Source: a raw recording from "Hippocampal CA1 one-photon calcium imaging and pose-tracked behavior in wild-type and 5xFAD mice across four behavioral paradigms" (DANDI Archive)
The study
The collection was made to ask how CA1 cells represent place, movement, objects and context across days, genotypes and treatments. In the plain open field, wild-type and 5xFAD (Alzheimer's model) mice explored a round 98 cm arena on three days, with saline or the NMDA-receptor blocker MK-801 injected before day 2.

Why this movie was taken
It is one recording of many, not chosen for its content. Mouse F12, 5xFAD male, 12 months, day 2, MK-801 0.3 mg/kg; the clip starts 145 s into the session, about 5 min after injection. GCaMP6s brightens as calcium rises in active neurons. Left: fluorescence through a GRIN lens. Right: local rise above each pixel's 30th percentile in this clip, diffuse background removed, black 0 to white +63.6%; field-wide changes show only on the left. 178 frames, about 0.33 s apart (10 averaged), 59.43 s; 2.47 µm pixels. Motion-corrected by the authors; lossy compression leaves blocky texture. One-photon light mixes depths. The mouse is not shown: it stayed by the wall; scored rearing at 0-2.0, 17.5-18.0, 32.6-33.7, 46.1-46.7 and 48.0-57.2 s; fastest 2 s averages (12-15 cm/s) at 16-18 and 38-44 s.

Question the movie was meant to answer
Where and when does CA1 calcium change during exploration under MK-801, and does it vary with movement or rearing?

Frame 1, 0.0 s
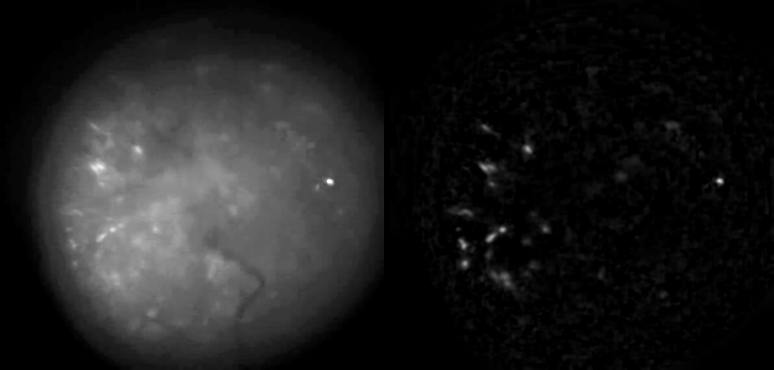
CA1 neurons, viewed through the lens, normally fire sparsely: pyramidal cells receive CA3 and entorhinal input, are restrained by local interneurons, and spike mainly in particular places or behavioural states. Spikes open voltage-gated calcium channels, and GCaMP6s reports that calcium with a decay of a second or more, so brightness here is a smeared record of recent firing. The CAG promoter is not specific to pyramidal cells, so some sources could be interneurons. MK-801 blocks NMDA-receptor channels, removing one route of dendritic calcium entry and weakening excitation of both pyramidal cells and interneurons, so its net effect on firing is not obvious. Its brain level peaks about 30 min after intraperitoneal injection of a lower dose [PMC6806415], so at five minutes the block is probably still building. At 12 months, 5xFAD mice are known to carry heavy amyloid, but nothing here labels plaques.

CA1 is not silent. Roughly a dozen compact or elongated sources sit above their own low level, most of them clustered toward one edge of the field, with one intense, isolated source near the opposite edge. The rounder spots are probably somata; the streaks may be dendrites or cells seen obliquely. Most of the remaining tissue shows diffuse glow without local rises, crossed by a winding blood vessel that absorbs light. The mouse is rearing now, but one frame cannot tie these cells to rearing, and the clustering could reflect focus or expression as well as activity.

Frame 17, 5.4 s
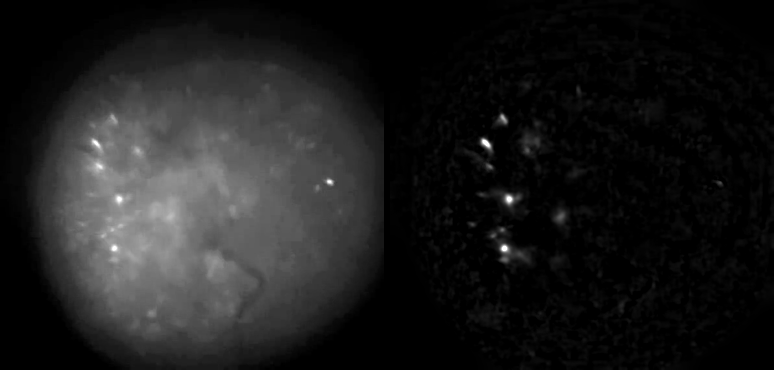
CA1 cells are taking turns: over these five seconds, activity passes among different neurons in the same edge cluster. Within the first second one source flares together with a thin streak running inward from it. The streak has lost about half its brightness by 1.7 s and shrinks to a small spot by 2.7 s, while the compact source stays near peak until 2.0 s and dims slowly afterwards. This fits a burst in a soma and its dendrite, where a larger surface-to-volume ratio would clear calcium faster, although continued spiking in the body or a streak belonging to a neighbour would look alike. Such transients show that MK-801 has not abolished calcium entry, probably through voltage-gated channels during spiking.

The largest recruitment comes between 2.4 and 3.4 s, just after the rear ends: a second bright cell joins with several smaller ones in the middle and lower cluster, then a third beside it by 3.4 s. Two more flare by 5.4 s as the earlier ones decline. A blurred glow nearer the centre is probably an out-of-focus cell. The first flare began during rearing and most others after it ended, so rearing alone does not explain them.

The isolated source across the field loses most of its local rise but stays bright, so its intensity is mostly standing fluorescence.

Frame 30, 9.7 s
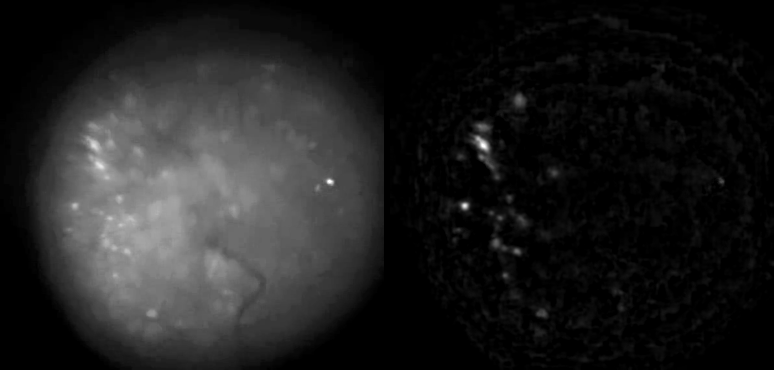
CA1 activity in the edge cluster goes through a lull and then restarts with a partly different set of cells. The two round sources that were strong at 5.4 s stay high until about 6.0 s, then fade to a trace by 8.4 s. Such a decline over about two seconds fits neurons that have stopped bursting while calcium is pumped out and GCaMP6s slowly releases it. Few cells replace them at first, so local activity bottoms out near 8.4 s.

By 9.1 s an elongated source flares where a compact one had been dimming, and by 9.7 s a streak runs inward from it. This could be renewed firing in the same cell and its dendrite, or an overlapping neighbour. A compact cell at the outer margin switches on between 9.1 and 9.7 s, as several weaker sources also rise.

No rearing was scored here, so neither lull nor restart needs it. Shared input or inhibition could group these cells, but so could chance; a focus shift alone would not explain the new cells.

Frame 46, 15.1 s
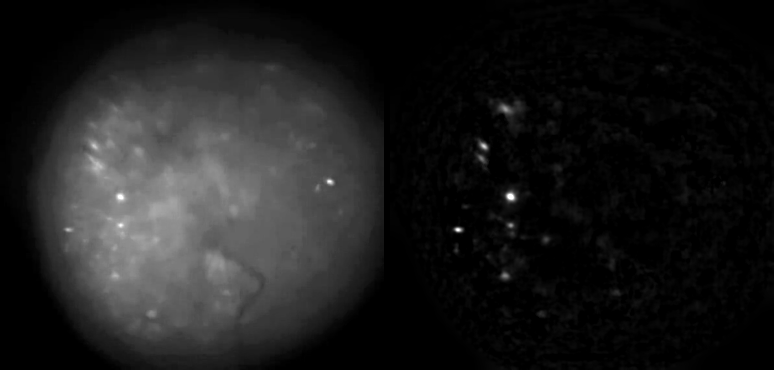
CA1's restart grows into a wave of partly overlapping firing, then narrows to a few cells. The elongated source resolves by 10.1 s into two compact bodies. The outer one had begun to rise at 9.1 s and its neighbour only at 9.7 s, and the neighbour also fades first, so these are probably two overlapping cells rather than one. The thin process running inward from them is lost by 13.4 s while the outer body stays bright and the other keeps about half its rise, which fits faster calcium clearance in a dendrite, or continued spiking in the bodies.

Around 12.4 s several small cells join in deeper within the cluster. At the outer margin, one cell fades as another rises and outlasts it. A blurred patch toward the centre glows from about 12.4 to 14.1 s, probably out-of-focus cells or dendrites.

One round cell peaks between 11.8 and 12.8 s, dims by 14.1 s and is bright again from 14.4 s, so it probably fired a second burst; MK-801 has not prevented repeated activation. No rearing was scored, and the wave peaked before the fast run at 16-18 s.

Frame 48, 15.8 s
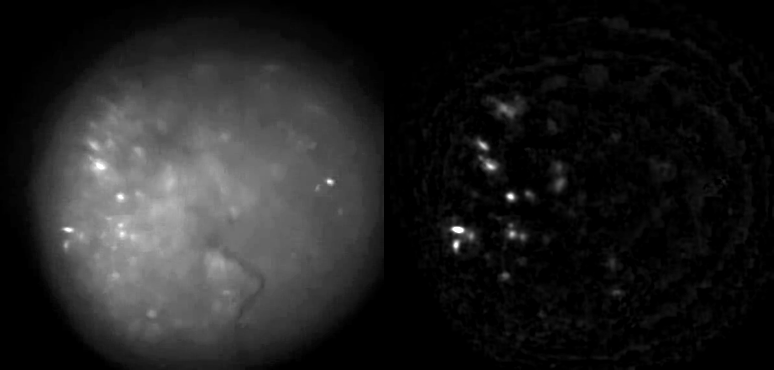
CA1 moves abruptly from the fading tail of the last wave to near-synchronous recruitment, as glow across the whole field jumps by about 11% between 15.1 and 15.8 s. Firing first resumes beside the lower of the two fading bodies: by 15.4 s calcium rises just inward of it, in a neighbour or in that cell's own process. Between 15.4 and 15.8 s, the outer-margin cell brightens sharply, the faint source beside it flares, and several small cells deeper in the cluster rise together, along with blurred patches toward the centre.

Onsets within one 0.33 s step fit a brief shared excitatory drive or release from inhibition, though this sampling cannot reveal spike order. The round cell dims meanwhile, so a uniform brightening cannot explain the local pattern. The field-wide glow rises far from the cluster too, so it is not just light spilling from these cells; it probably sums out-of-focus cells and neuropil, although focus or blood-flow changes could contribute.

The event comes just before the 16-18 s fast run and well before rearing at 17.5 s. A link to running onset is possible, but one coincidence cannot establish it.

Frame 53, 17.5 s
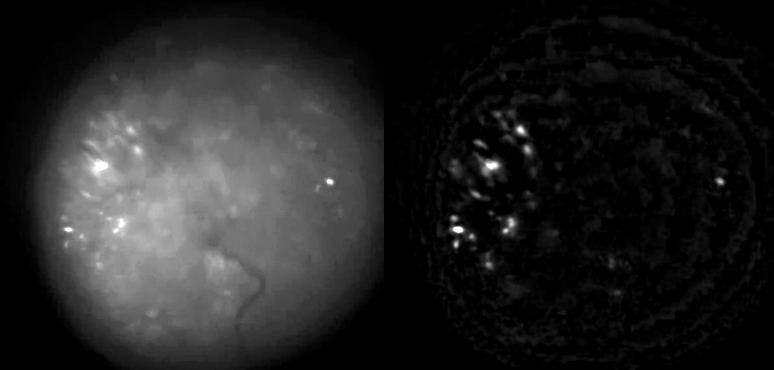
CA1's sudden recruitment at 15.8 s proves to be the first step of a staggered build-up lasting through the fast run, while the field-wide glow climbs further and is close to its highest by 17.5 s. The outer-margin pair stays bright before its smaller member eases by 17.5 s, while the round cell fades over about a second. New cells join meanwhile: one at the cluster's inner border rises faintly at 16.5 s and sharply by 16.8 s, and its neighbour follows by 17.5 s. The cell that had come on at 15.4 s beside the two earlier bodies eases, then flares again by 17.1 s, as a deeper group strengthens.

The central patches that rose at 15.8 s fade as these cells brighten, so individual cells are not simply following the general glow. Staggered onsets fit cells with different input tuning, perhaps to successive places along the run, but repeated passes would be needed to show this. A focus shift could add to the change. Across the field, the isolated source regains a local rise, so it may be active too.

Most recruitment precedes the rearing scored from 17.5 s, so rearing itself cannot have started it; running remains a candidate.

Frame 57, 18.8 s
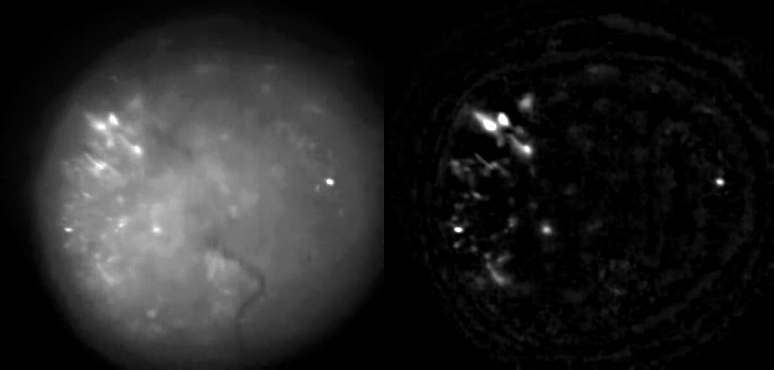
CA1 hands its activity to another group as the mouse slows from its fastest running and the brief rear ends. It is not yet still, averaging about 9 cm/s from 18 s, and the field-wide glow stays near its highest. The cell body that flared by 17.1 s fades, leaving a thin process visible beside it, while the outer-margin cell stays bright as its partners weaken. At the inner border, the first cell dims as its neighbour peaks around 17.8-18.1 s.

New recruitment is staggered. A solitary cell toward the centre switches on by 17.8 s, during the rear, and stays bright. An elongated source near the cluster's upper margin appears by 18.1 s and intensifies through 18.8 s; a compact neighbour flares mostly in the last step. That continued rise suggests repeated spikes adding calcium faster than it is cleared. The isolated source also strengthens across the field, supporting real activity there.

The strongest onsets follow the scored rear but fall within continued locomotion, so they could reflect movement, changing location or the end of the rear; none is established. Opposite changes in nearby cells argue against uniform brightening, but a focus shift could help expose processes.

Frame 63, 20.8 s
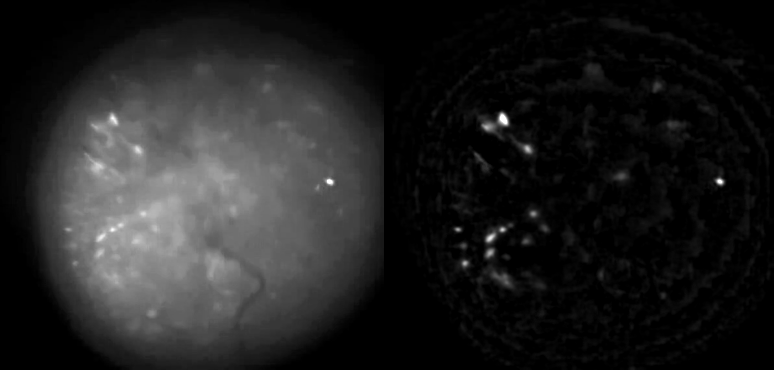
CA1 activity moves from the upper group to a curved row of small sources lower in the edge cluster while the mouse keeps moving at about 9 cm/s and the field-wide glow remains high. The first source appears by 19.8 s, a second just inward of it by 20.1 s, while the innermost point rises from a trace at 20.1 s to clear brightness at 20.8 s. The beads could be a process with varicosities, as on some interneuron dendrites and axons, or a row of separate cells. Spikes cross a dendrite in milliseconds, so this lag favours separate cells or a slower local calcium rise over a single spike.

Meanwhile, the elongated upper source fades from about 20 s while its compact neighbour stays bright, so they are probably separate cells. The outer-margin and solitary central cells dim gradually as another small cell near the margin switches on by 20.1 s. The isolated source stays bright, arguing against general dimming, though a tilt in focus could help reveal the beads. No rearing is scored, so ongoing locomotion is the likelier behavioural partner.

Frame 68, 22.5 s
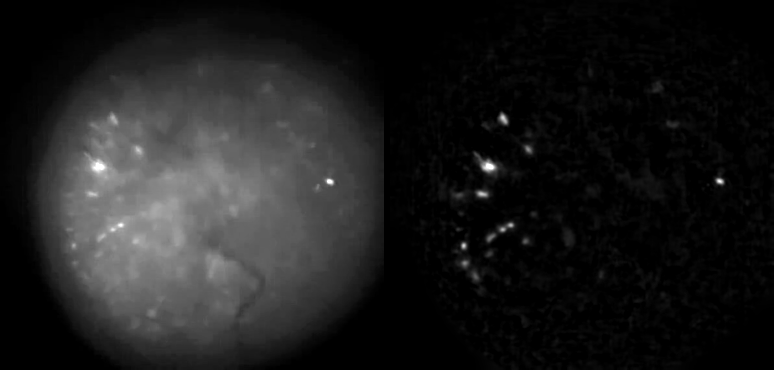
CA1 activity passes back to the middle of the edge cluster, and then glow across the whole field drops by about 12% between 21.8 and 22.5 s, as average speed falls from about 9 to 1 cm/s around 22 s. A cell body at the inner end of a thin streak begins brightening by 21.5 s and is intense by 21.8 s, when a compact source below it also appears. The streak was the process left behind as the body that flared by 17.1 s faded, so this is probably that cell bursting again with its dendrite. A small cell at the lower outer margin rises over the same steps, hinting at shared drive. The latter two ease clearly by 22.5 s, while the streak-bearing body stays nearly as bright, as its slow indicator or continued spiking would allow.

The curved row does not brighten in a simple inward order: its outer beads fade, the small point farthest inward fades too, and a bead between them strengthens. That favours separate cells over activity travelling along one process. The upper compact cell dims steadily.

The field-wide fall is faster than these cells' own decay, so the diffuse glow and the local bursts are partly separate signals. Reduced neuropil input at the stop would fit, though focus or blood-flow changes could add to it.

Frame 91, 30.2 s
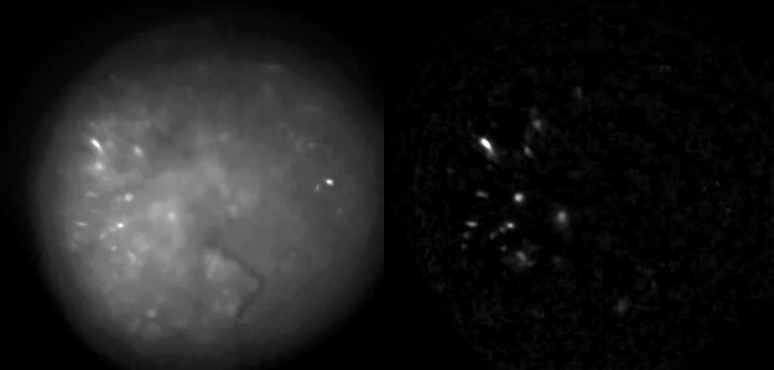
CA1 passes through another lull, a broad burst of recruitment and a narrowing to a few cells while the mouse barely moves, averaging 1-3 cm/s, and no rearing is scored. Field-wide glow stays mostly low. The 22.5 s group has dimmed by 23.8 s. By 25.2 s a round cell below the curved row and an outer-margin cell fire strongly, and the inner-border cell that followed its neighbour at 17.5 s rebounds. By 26.2 s the streak-bearing body and the compact cell below it flare together again, and the small lower outer-margin cell rises with them as it did at 21.8 s. Their repeated grouping hints at shared input, although two coincidences are weak evidence.

The burst then decays unevenly: the round cell fades steadily after 26.5 s, while the compact cell dips and recovers near 28.5 s, probably through renewed spiking. A process running inward from the inner-border cell, probably a dendrite, fades somewhat before its body. An elongated cell above the streak-bearing body weakens after 26.2 s, then fires harder by 30.2 s, soon after a new round cell appears deeper in.

Across the field, the isolated source loses its local rise but keeps its standing fluorescence, so its active bout has probably ended.

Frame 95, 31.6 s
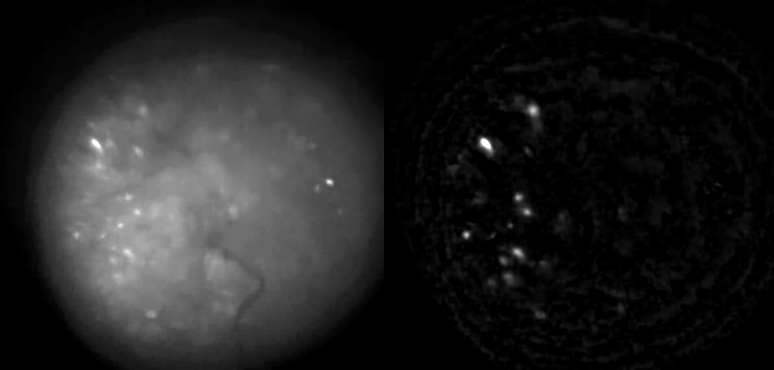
CA1 begins another staggered recruitment, about a second before rearing is scored at 32.6 s, and glow across the field rises by about 11% by 31.6 s although the mouse is not running fast. Between 30.9 and 31.2 s, a cell beside the deeper round cell, another at the outer margin and several sources lower in the cluster rise together. By 31.6 s the lower group strengthens, and a cell near the upper border flares with a faint tail toward where a weaker glow had been, perhaps its dendrite or a neighbour.

Activity also shifts between cells: the round cell peaks around 30.9-31.2 s and eases as its new neighbour holds, while the curved row and a blurred patch toward the centre fade. The intense elongated cell above stays near its peak, so it is probably still spiking.

The near-common onset hints at a brief shared drive, as at 15.8 s. It could accompany preparation to rear, but the earlier surge came before a fast run and others had neither, so rearing is not required. Simultaneous fading argues that the local changes are not just the field-wide rise, but the tissue shifts sideways by about a micrometre here, so a small focus change could contribute.

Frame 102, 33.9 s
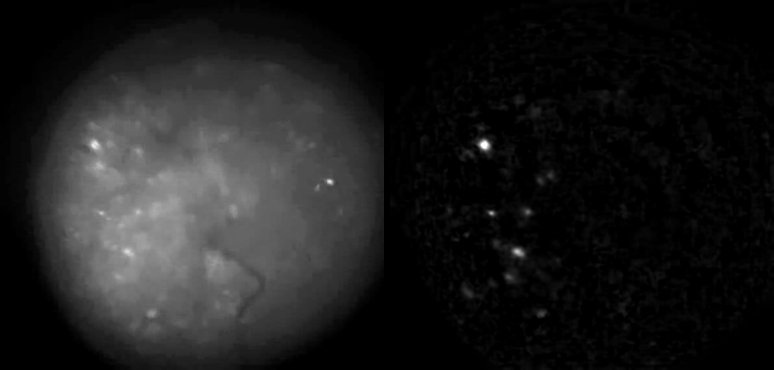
CA1's recruitment peaks just before the scored rear and collapses during it, and the field-wide glow follows the same course, peaking near 32.2 s and falling by about 13% by 33.9 s. By 31.9 s a thin streak lights up inward of the intense elongated cell. The earlier streak-bearing body stays dark, so this is a different process: probably a dendrite of the elongated cell or a row of neighbours. At 32.2 s small mid-cluster cells and a compact lower cell flare, and a few at the outer margin rise, while the upper-border cell gains a neighbour. Most fade over the next second. The streak halves within about a second while the elongated body stays bright, which fits either faster clearance in a dendrite or continued spiking in the body.

Some cells diverge. A blurred patch toward the centre appears by 32.6 s and wanes, while a cell low in the cluster strengthens again from 33.6 to 33.9 s, suggesting a second burst. The intense cell stays bright but becomes rounder, perhaps as an overlapping process or neighbour quiets.

The surge could thus relate to preparing to rear rather than to sustained upright posture, although one coincidence proves little. The field-wide change probably includes summed neuropil activity; focus or blood-flow changes may contribute.

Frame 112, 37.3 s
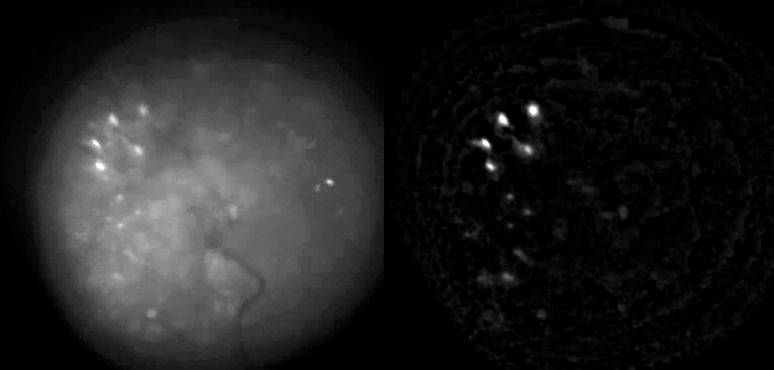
CA1 passes its activity from lower, mid-cluster cells to an upper group, which ignites in sequence just before the 38-44 s fast run as the field-wide glow rises gradually. After the rear, a compact mid-cluster cell flares by 34.6 s, peaks near 34.9-35.3 s and has lost more than half its rise by 36.3 s, a brief burst. Small outer-margin cells rise beside it and fade.

The intense elongated cell regains its outward tail by 34.6 s, supporting an overlapping process or neighbour, and stays bright past 36.3 s before easing, so it has probably fired for several seconds. An upper cell then appears at 36.3 s and is intense by 36.6 s, when the inner-border cell and the streak-bearing body below the elongated one join. Another upper-margin cell follows by 37.3 s, as a thin process extends outward from the inner-border cell, probably its own dendrite; it peaks about half a second after the body.

Staggered onsets suggest loosely shared input, perhaps linked to location or preparation to run. The tissue shifts by about a micrometre near 36-37 s, too little in-plane to create these cells, and fading lower cells argue against uniform brightening; focus could still contribute.

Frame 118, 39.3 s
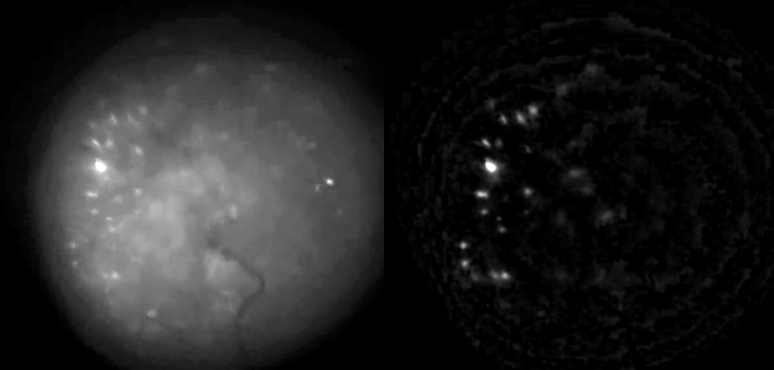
CA1 shifts its firing from the upper group to a chain of cells down the cluster's outer side as the 38-44 s fast run begins and the field-wide glow stays high. The inner-border cell shrinks to a trace by 39.3 s. Its thin process is lost by about 38.3 s, but body and process have been fading together, so this is not clear evidence of faster dendritic clearance. The two strongest upper cells dim gradually as a new neighbour lights between them at 38.3 s.

The sharpest step is 38.3-38.6 s, when the compact cell below the streak-bearing body switches on, and the small lower outer-margin cell follows through 38.9 s. The streak-bearing body, already bright, intensifies through 39.3 s. This is the grouping seen at 21.8 and 26.2 s; a third joint burst strengthens the case for shared input, although the streak-bearing body had started two seconds earlier this time. A mid-cluster cell appears last. Blurred central patches suggest out-of-focus activity.

Like the 15.8 s surge, this one accompanies a fast run, strengthening a link to running or changing location, though similar surges occurred without one. Neighbouring cells fade as others rise, so the local pattern is not just the brighter field.

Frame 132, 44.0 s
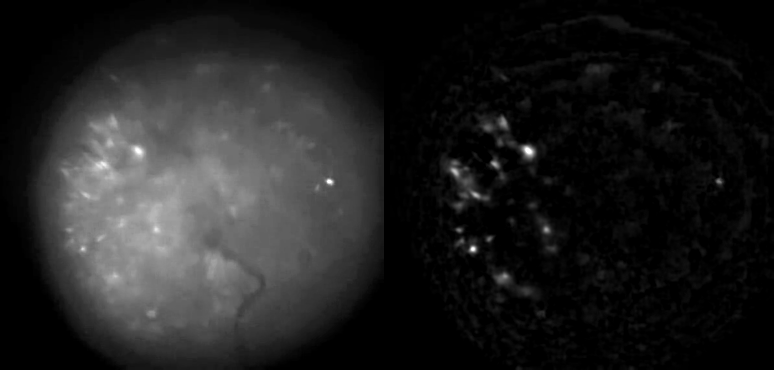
CA1 passes activity through several sets of cells during the 38-44 s run, so continued running does not sustain one fixed ensemble, even though glow across the field stays high and peaks near 39.6 s. By 40.0 s the inner-border cell flares, with processes extending outward and inward from it, and a compact cell below it has joined over the previous half second. These are not the streak-bearing pair, which sits nearer the margin and is already fading or about to fade.

Their decay differs. The processes have lost half their rise by 41.3-41.6 s while the inner-border body stays near peak to 42.3 s, and the compact cell nearly disappears by 43.3 s. The body dims, then brightens again by 44.0 s, probably through renewed spiking. The streak-bearing body fades over about three seconds. The solitary cell nearer the centre that came on at 17.8 s fires again by 42.3 s and wanes, as the low pair recovers from a dip.

Such turnover would fit place tuning along the run, though position is not shown. By 44.0 s a small lower cell flares and blurred streaks spread along the outer margin, where out-of-focus cells or a focus change may be responsible. The isolated source has regained a modest rise.

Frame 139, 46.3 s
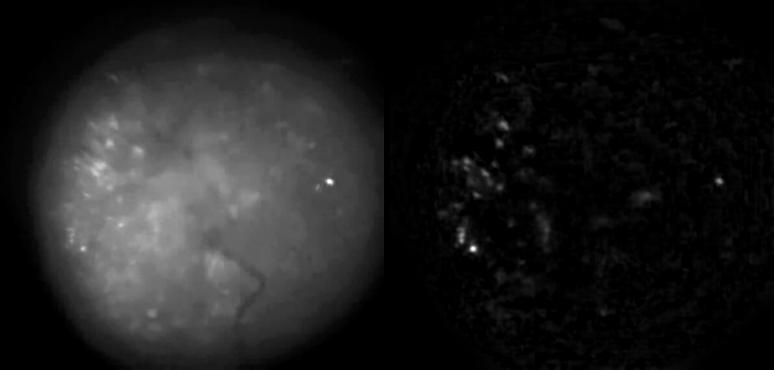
CA1 winds down after the fast run while a small group low in the cluster fires anew, and glow across the field falls from 45.3 s as the mouse slows. The inner-border cell dims steadily from 44.0 s and has lost most of its local rise by 45.7 s, so its renewed spiking has probably stopped. The low pair and the outer-margin streaks also fade, more gradually. The small lower cell dips around 44.7-45.0 s, then is bright again by 45.7 s, which fits a second burst. A short row of sources lights beside it by 46.0 s, perhaps neighbours sharing input or a beaded process. Another cell between this group and the centre flickers on at 45.3 s and is nearly gone by 46.3 s.

The lower cell recovers before rearing is scored at 46.1 s, so upright posture did not start its burst, though preparation to rear could have contributed. Beyond the centre, a blurred patch emerges, and the isolated source holds its rise, countering the general decline. The upper patch resolves into compact sources as the streaks fade, which could reflect out-of-focus cells falling quiet or a small change of focus.

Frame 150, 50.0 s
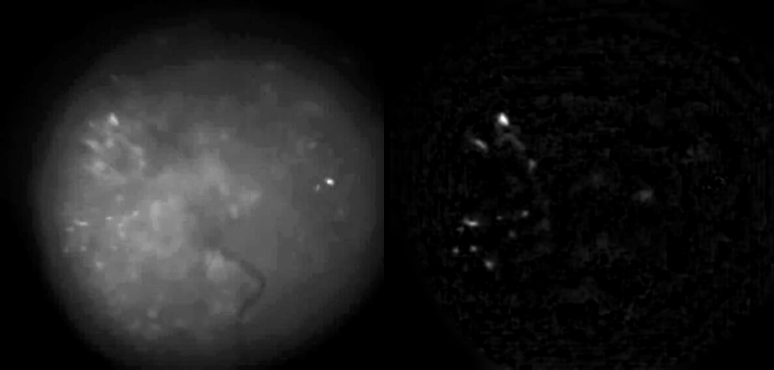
CA1 makes a brief, modest recruitment just before the long rear, then quiets as the mouse stays up: field-wide glow falls by about 14% between 47.7 and 50.0 s, to nearly its lowest so far. During the gap between rears, a cell beside the short row flares with an inward tail by 47.0 s, as the small lower cell dims. By 47.7 s several upper and outer-margin cells have joined, mostly weakly, just before rearing resumes at 48.0 s. A rounder mid-cluster cell peaks around 48.3 s with blurred patches toward the centre, and fades by 49.4 s as its small inner neighbour stands out.

This repeats the sequence around the 32.6 s rear, a rise beforehand and a fall during it, modestly strengthening a link to preparing to rear. The fall could equally follow from moving little, since the mouse now averages about 2 cm/s.

An upper cell ignites by 49.4 s and is intense by 49.7-50.0 s, well into the rear, so upright posture does not silence CA1. Faint branches below it may be its dendrites or a neighbour's. The isolated source loses its local rise meanwhile.

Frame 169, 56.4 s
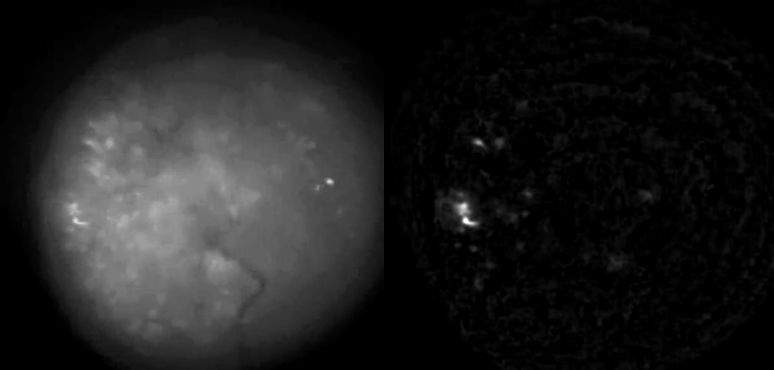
CA1 is at its quietest during this continuous rear, yet keeps rotating its active cells, so a held upright posture neither silences the network nor fixes one ensemble. Field-wide glow and local activity sink together, the glow to its lowest so far near 53.4 s, while the mouse averages 1-2 cm/s; low movement and posture cannot be separated here. The upper cell that was intense at 50.0 s fades to a trace by 53.1 s. Its faint branches largely vanish by 51.0-51.4 s while the body keeps about half its rise, which fits dendrites clearing calcium first, though a neighbour's process remains possible. An elongated cell beside it peaks near 52.4 s and persists, probably through repeated spiking. A compact inner cell flares by 52.0 s and is gone by 55.4 s; a lower one fades sooner.

After the lull, an outer-margin cell that had dimmed fires again by 54.1 s. A neighbour appears faintly by 55.1 s and peaks near 56.1 s, when both sit within a diffuse glow, perhaps scattered light, neuropil or deeper cells. Their adjacent bursts hint at shared local drive. By 56.4 s the field-wide glow has also begun to recover, before rearing ends at 57.2 s.

